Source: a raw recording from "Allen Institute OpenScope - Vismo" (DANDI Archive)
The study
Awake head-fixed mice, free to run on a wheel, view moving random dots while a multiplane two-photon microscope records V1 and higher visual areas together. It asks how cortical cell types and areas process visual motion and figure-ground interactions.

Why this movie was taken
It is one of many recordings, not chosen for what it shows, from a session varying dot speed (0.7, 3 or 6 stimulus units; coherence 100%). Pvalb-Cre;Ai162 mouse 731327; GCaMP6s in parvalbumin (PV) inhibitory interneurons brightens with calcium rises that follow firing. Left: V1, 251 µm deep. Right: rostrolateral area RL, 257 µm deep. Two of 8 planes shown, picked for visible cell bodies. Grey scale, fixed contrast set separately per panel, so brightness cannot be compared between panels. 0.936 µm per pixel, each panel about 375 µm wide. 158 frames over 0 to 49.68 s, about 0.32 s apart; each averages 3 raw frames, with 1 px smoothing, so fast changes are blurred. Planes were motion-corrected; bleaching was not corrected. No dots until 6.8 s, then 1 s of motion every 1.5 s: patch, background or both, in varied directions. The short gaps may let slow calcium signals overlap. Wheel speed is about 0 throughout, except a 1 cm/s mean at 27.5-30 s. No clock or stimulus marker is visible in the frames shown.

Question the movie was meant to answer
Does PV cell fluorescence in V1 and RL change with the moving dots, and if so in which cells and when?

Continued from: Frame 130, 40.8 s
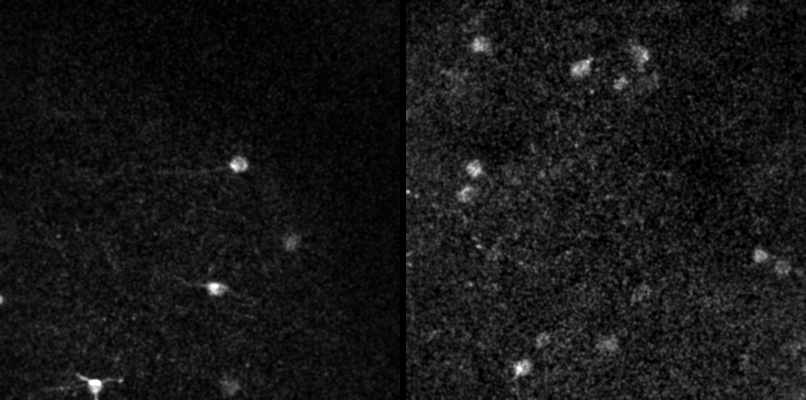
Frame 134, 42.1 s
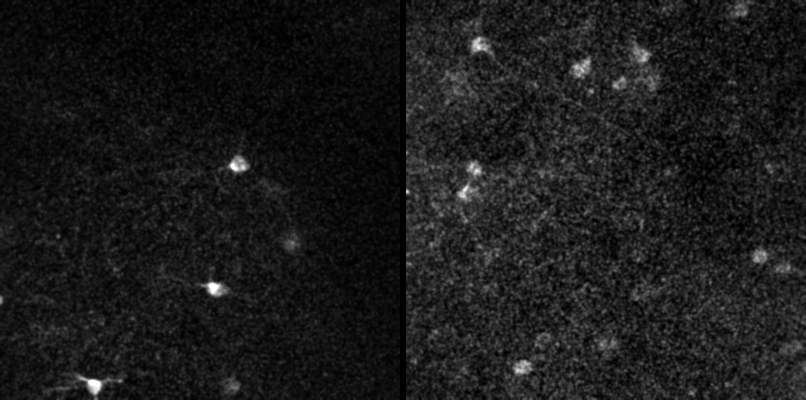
V1 PV cells again gain signal with patch plus fast background motion (from 41.4 s). The neurite haze rises by about a third between 41.1 and 42.1 s, the upper soma by nearly half from 41.5 s, and the lower-edge and central somata strengthen too. Coming one bout after a similar gain, this supports visual excitation of V1 PV cells as a group, with their inhibition probably rising in step. The upper cell's long process changes clarity and a faint curved one appears beside it, so a small focal shift may be added.

RL haze also thickens from 41.5 s and stays high through 42.1 s. Pooled calcium in PV neurites could rise this soon if motion excites RL, but the gain is spread evenly, so stray screen light may contribute, and focus has probably moved as well: a process arches from the upper-left cell and a long thin neurite crosses the tissue beyond it.

RL somata do not rise as a group. The lower bright cell and upper left-pair cell do not gain, while the upper-left cell brightens and the lower left-pair cell strengthens from 41.5 s, then narrows to an oblique streak pointing at its neighbour.

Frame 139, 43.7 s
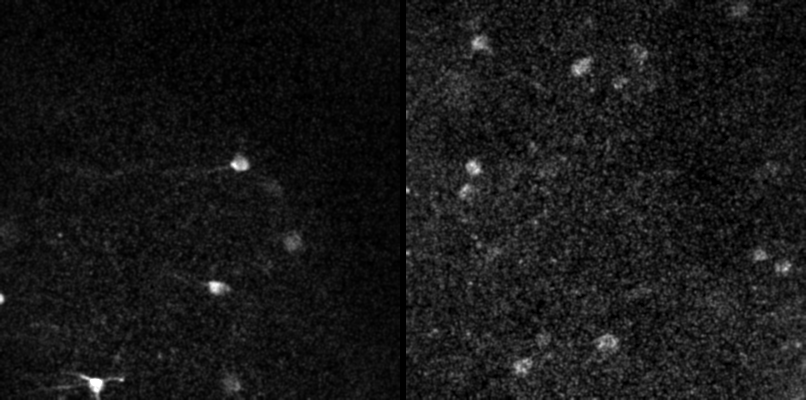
V1 PV cells stay near their brightest so far. At 42.4 s, as the fast background bout ends, the neurite haze is at its highest and the upper soma is brighter than in any earlier bout. With patch and background moving from 42.9 to 43.9 s the haze holds without a new step, the lower-edge cell edges up, and a cell at the left edge strengthens sharply to 43.4 s. Short gaps between bouts probably let calcium overlap, so continued excitation keeps the cells up without a separate rise. The central soma instead dims from its 42.4 s peak, so V1 cells are not uniform.

RL PV cells exchange signal. The right-hand soma of the lower group strengthens gradually from about 43.0 s and shows a clear round body by 43.7 s, as slow GCaMP6s would after local excitation, but it had vanished around 37 s and its lower bright neighbour dims, so returning focus is at least as likely. The outer right-hand cell gains by 42.7 s, before this bout, and the upper-right somata weaken. RL haze thins by 43.7 s, so motion does not sustain it.

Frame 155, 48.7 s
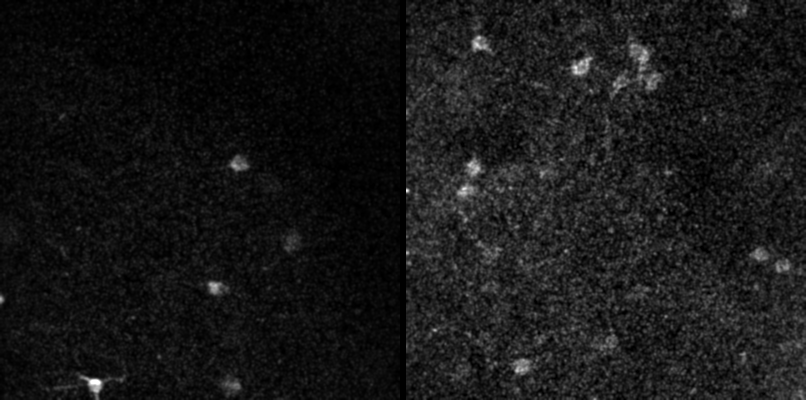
V1 PV responses weaken over repeated background bouts. The bout from 44.4 s still lifts the neurite haze by about 30%, but those from 45.9 and 47.4 s bring only small rises, and by 48.7 s the upper and central somata and the faint right-hand cell have lost roughly a third to a half of their signal. The lower-edge cell falls less. Adaptation of the visual input, or falling arousal, would lower excitation to many PV cells like this; a drift in focus, or the change of direction between bouts, could also contribute.

RL cells are mostly out of step. The outer right-hand cell rises from 45.6 s, holds until about 46.2 s and fades again, and the lower bright soma is brighter near 45.2 s and then dims. A cluster of upper-right somata stays weak through 47.1 s, begins to strengthen by 47.8 s and stands out by 48.7 s, as the haze around it thickens. Shared input from neighbouring pyramidal cells could do this, but earlier bouts brought no such rise here, and sharper rims and fine processes appear with it, so refocusing is at least as likely. The right-hand soma of the lower RL group fades and is nearly gone by 48.7 s, while the lower left-pair soma recovers from 47.1 s.

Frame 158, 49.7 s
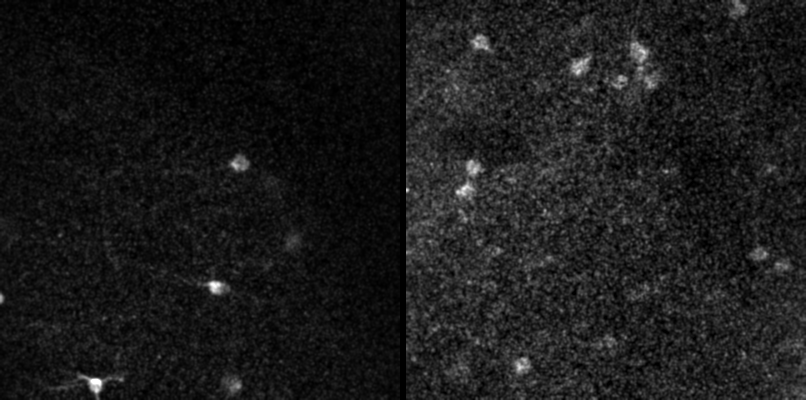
V1 PV cells recover with the last background bout, which starts at 48.9 s at the fastest dot speed. The neurite haze is about 45% higher by 49.7 s than at 48.7 s, the lower-edge soma gains from 49.0 s, and the central soma, little changed at 49.0 s, brightens by 49.4 s and stays bright. The upper soma rises only slightly. Fresh visual excitation fits, and the recovery argues against bleaching as the main cause of the recent dimming. Fine processes appear beside the central cell, so some refocusing is possible.

In RL, the upper-right cluster holds its gain and the haze stays high, but both were rising before this bout. The lower left-pair soma strengthens modestly while the outer right-hand cell fades.

Across the movie, V1 PV cells as a group follow moving backgrounds but not the small patch alone: their haze rises in 17 of 22 background bouts, and the upper and lower-edge somata in 15 and 13 of 22, each in only 1 of 7 patch-only bouts. Larger receptive-field coverage is the likely reason. RL cells change more individually, with occasional shared gains that no type of bout predicts.

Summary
PV interneurons receive thalamic and local pyramidal excitation and return fast inhibition, setting gain in V1 and RL. GCaMP6s reports their firing slowly, through calcium. Some cells already drifted before any dots. In V1, the haze of PV neurites steps up at 8.5 s, just after the first moving background, and afterwards rises with most background bouts, falling back when only a patch moves (11.3-13.9, 15.8-16.8, 36.9-38.9 s). The upper and lower-edge somata follow it, peaking near 10.8, 28.8 and 42.4-43.7 s, fading together late, and partly recovering at the end; the central soma follows less. In RL, cells change more individually: the lower bright soma rises by 6.6 s, around 21.5, at 27.5 and from 38.0 s, and the upper left-pair soma jumps at 22.8 s. Shared RL gains of several somata and haze occur near 7-9, 22-23, 38-39 and 48.7 s. The slow walk (27.5-30 s) coincides with a V1 high but not with a shared RL rise. Both planes shift together, so brain movement adds to many single-cell changes.

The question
Yes for V1. When the background moves, V1 PV signal rises within about a second: haze in 17 of 22 bouts, the upper soma in 15 and the lower-edge soma in 13, against 4, 1 and 1 of 7 patch-only bouts. The difference between bout types survives allowing for in-plane movement in both somata. The gain follows the shapes of somata and neurites, so it is not just screen light, though light may add to the even haze. The same haze locking to background motion appears in two other recordings from this mouse. The central, faint right-hand and bottom cells are less certain. Direction and speed effects cannot be judged from so few bouts.

For RL, no cell reliably follows either kind of bout. Its faint, even haze ripple during background bouts could be screen light. Its larger gains outlast bouts or begin before them, and axial focus is not controlled, so weak or tuned responses could be hidden.

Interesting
First, V1 PV cells answer backgrounds but barely the patch. The patch may miss their receptive fields, or PV cells may pool over wide areas; mouse V1 PV cells vary in size preference (PMC5289925). Confidence is high for the difference, low for the cause. Mapping receptive fields and moving the patch onto them would test it.

Second, several RL somata and the surrounding haze gain together near 22-23 and 38-39 s, while V1 haze is flat or low. Local RL network events could do this, or tissue returning to one depth. Confidence is low to moderate. A calcium-independent red label, z-stack matching and pupil tracking would separate them.

Third, not every background works: bouts at 29.3 and 35.4 s bring little or no V1 haze rise, and responses weaken from 45.9 to 48.7 s before returning with fast dots. Adaptation, arousal or direction tuning could explain this; confidence is low. Randomised repeats with longer gaps would distinguish them.

